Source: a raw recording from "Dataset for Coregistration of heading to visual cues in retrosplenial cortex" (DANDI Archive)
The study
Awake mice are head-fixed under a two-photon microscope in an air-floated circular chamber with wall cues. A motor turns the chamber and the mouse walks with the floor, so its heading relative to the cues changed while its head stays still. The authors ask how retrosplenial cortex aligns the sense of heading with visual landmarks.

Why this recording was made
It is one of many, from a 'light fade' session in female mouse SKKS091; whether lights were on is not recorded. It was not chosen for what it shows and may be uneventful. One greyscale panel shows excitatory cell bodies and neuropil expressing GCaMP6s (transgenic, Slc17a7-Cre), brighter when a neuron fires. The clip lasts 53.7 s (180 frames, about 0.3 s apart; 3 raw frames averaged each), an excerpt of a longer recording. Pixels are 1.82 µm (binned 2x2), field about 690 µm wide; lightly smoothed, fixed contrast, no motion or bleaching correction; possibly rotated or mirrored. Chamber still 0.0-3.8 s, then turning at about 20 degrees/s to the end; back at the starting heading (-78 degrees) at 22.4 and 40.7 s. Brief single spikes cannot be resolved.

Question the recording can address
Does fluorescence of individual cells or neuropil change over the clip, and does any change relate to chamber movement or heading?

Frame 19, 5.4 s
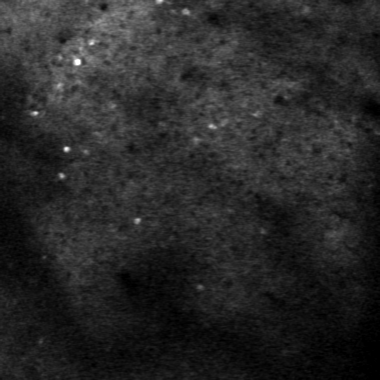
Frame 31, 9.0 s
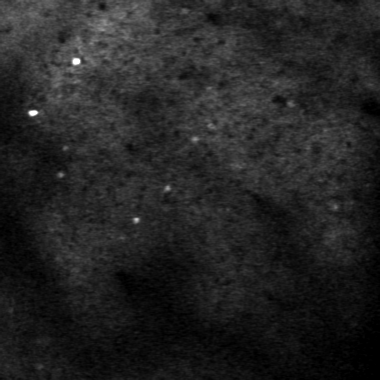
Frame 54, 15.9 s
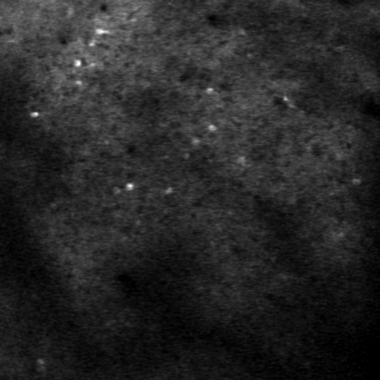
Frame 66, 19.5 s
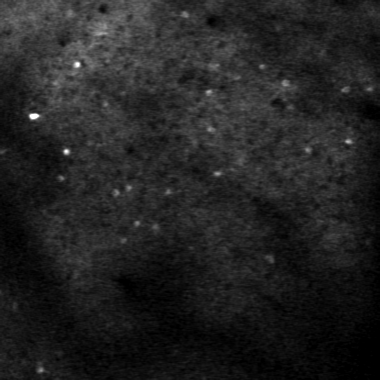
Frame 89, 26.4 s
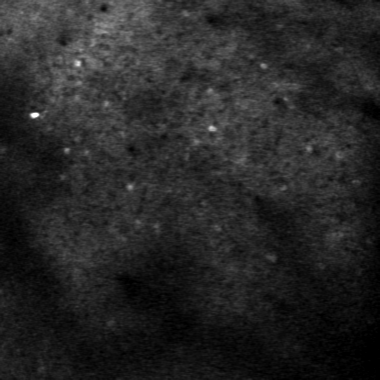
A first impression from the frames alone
Left-side cell pair repeatedly fires in the same order, upper leading and lower lagging and sometimes outlasting. Seen: in four bouts the upper soma is bright first and the lower one follows about 1 s later. At 4.5 s only the upper is clear and both are by 5.4 s. At 18.3 s only the upper is visible and the lower joins by 19.5 s. At 32.1 s the upper is bright and the lower faint, then both are clear at 33.6 s. At 45.0 s only the upper shows and the lower climbs through 45.9–46.2 s. The lower is the brighter of the two at 7.5–9.0 s and again at 51.9–53.7 s. The bouts fall at different headings and the order never visibly reverses. Known: GCaMP6s rise and decay blur timing over about a second. Inference: this could be a fixed sequence within a small assembly (direct or shared delayed input), independent of heading. Alternatively the lower cell may fire less and build calcium more slowly. The notes treat these cells separately and do not describe the order.

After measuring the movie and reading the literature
Two neurons often brighten in same order
In one 54-second clip, one mouse neuron brightened clearly before a neighbour about 50 µm away in four of six shared episodes and together with it in the other two, each also brightened alone, and similar ordering links far-apart cells across the field.

Two excitatory cell bodies 50 µm apart in one retrosplenial clip do tend to brighten in the order described. The upper is clearly first in 4 of 6 shared events, by 0.38 to 1.09 s; two events that the reader missed are ties within a frame, and none clearly reverses. The delay is not fixed. The upper also rises alone at 2.4 and 29.7 s, the lower at 52.2 s, and the late "outlasting" is that separate lower transient.

On six events this pair alone proves little: a sign test on the four resolved events gives p = 0.125, and against all frequently active pairs its asymmetry is unremarkable (familywise p 0.83). An all-cell test found no excess of ordered pairs, 84 against 80. That test mixes in cells sharing one or two events. Restricting to pairs with at least four shared onsets changes the answer: 8 of 43 keep one direction throughout, against about two expected, and 8 of 25 in another clip of the same mouse, but 0 of 6 in a third. By fraction, the first result weakens to p = 0.07. Six of the eight are 273-512 µm apart, and the upper cell is itself the follower in three. I therefore read the pair as one example of early and late recruitment across the field, rather than a private local assembly. Two of two close pairs were ordered, too few to exclude a local effect.

The cause is untested. Removing the population mean leaves the pair well correlated (0.53 of 0.61), so simple global drive is not enough, while removing lagged population drive reduces the lag peak from 0.39 to 0.15. The lower cell trails the population only through the 45 s burst. No behaviour is in the file.

Could the image processing have made it? Three-frame averaging hides lags below 0.3 s but cannot make one near 1 s. Display clipping affects 20 frames of the upper cell and 2 of the lower, all after the upper's rise began; it can stretch a lag slightly. There is no projection. Tissue movement makes the 45 s lag least secure. The clip is 540 of 10,050 raw frames, so consistency may be luck of the excerpt. Cell-specific rise speed or missed early spikes remain open, although lag grows with the lower cell's amplitude, unlike a simple threshold.

The pair is absent from the other movies opened, and the source passages I read do not discuss such order. The nearest opened paper reports position-tied retrosplenial sequences. What remains new is weak ordering not tied to one heading. Headings at onset are scattered, but three turns cannot test tuning. Spike inference over the full 10 Hz recording would decide.

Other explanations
1. Chance order, picked by eye: about 20%. For: 4 of 4 resolved events gives two-sided sign p = 0.125; pair jitter p 0.04-0.055 uncorrected, family-wise p 0.80-0.83 among frequently active cells. Against: field-wide excess above.
2. Brightness, kinetics or detection threshold: about 15%. For: lower is dimmer in 5 of 6 shared rises (equal in 1); wide-field GCaMP6 imaging misses most 1-2 spike events (PMC8060029). Against: 20% and 50% lags agree; lag grows with lower's amplitude (rho 0.89, p 0.019, n = 6), opposite to a simple threshold. Not tested: spike inference at the raw frame rate.
3. Fixed pair-specific sequence or small local assembly: about 10%. For: 0 of 6 reversed; lower is upper's strongest follower; 2 of 2 qualifying pairs at 30-80 µm are ordered (jitter p 0.003, but only two pairs); residual correlation stays high; circular shift 0 of 156 (liberal). Against: lag 0-1.1 s, each cell fires alone, most ordered pairs are distant, a cell about 300 µm away leads lower as strongly (1.42 versus 1.34). A planted rigid 0.9 s follower ranked first, asymmetry 2.19, well above this pair.
4. Depth or lateral motion: about 5%. Local image similarity falls to 0.54 at 44.4 s and stays near 0.73-0.75, so the 45 s lag is least secure; it is 0.80-0.87 during the 4-6 and 31-33 s bouts.
5. Row-scan timing: a few ms, excluded. Heading: scattered, but under three turns cannot test tuning.

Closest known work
PMC5557927 (passages opened), nearest: retrosplenial neurons fire in repeated sequences during treadmill running. Same area and method; those are tied to position over many laps. Left as new here: order across events at scattered headings, in six events only.
PMC6658836 (passages opened): adjacent pairs in anaesthetised rat S1 have somewhat unique spike-correlation patterns; other area, far faster scale.
PMC10932540 (passages opened): retrosplenial and thalamic heading signals synchronous within about 20 ms; not pairs within retrosplenial cortex at about 1 s.
PMC8060029 (passages opened): detection limits; bears on rival 2.
PMC8376248 (search abstract only): stable co-active ensembles; the abstract does not describe order.
PMC4168681 (search abstract only): spike packets in auditory cortex, much faster.

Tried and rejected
First registration failed on a library argument and one later script on syntax. The all-cell asymmetry test gave 84 against 80 and first led me to call the order chance; it is dominated by cells with one or two shared onsets, so I reran it on frequently active cells: 7 of 506 ordered pairs against 1.9 expected, but familywise p 0.83. In the same all-cell test rec_16005563 and rec_16005550 were at chance and rec_16005570 slightly above (23 against 13.5). My earlier claims that traces were not clipped, that lower was dimmer in four of six, and that lower lags the population generally are withdrawn. The onset detector finds 5 shared onsets (lags 0.9, 0.3, 0, 0.6, 0.9 s) and omits the 37 s event, which half-rise adds.

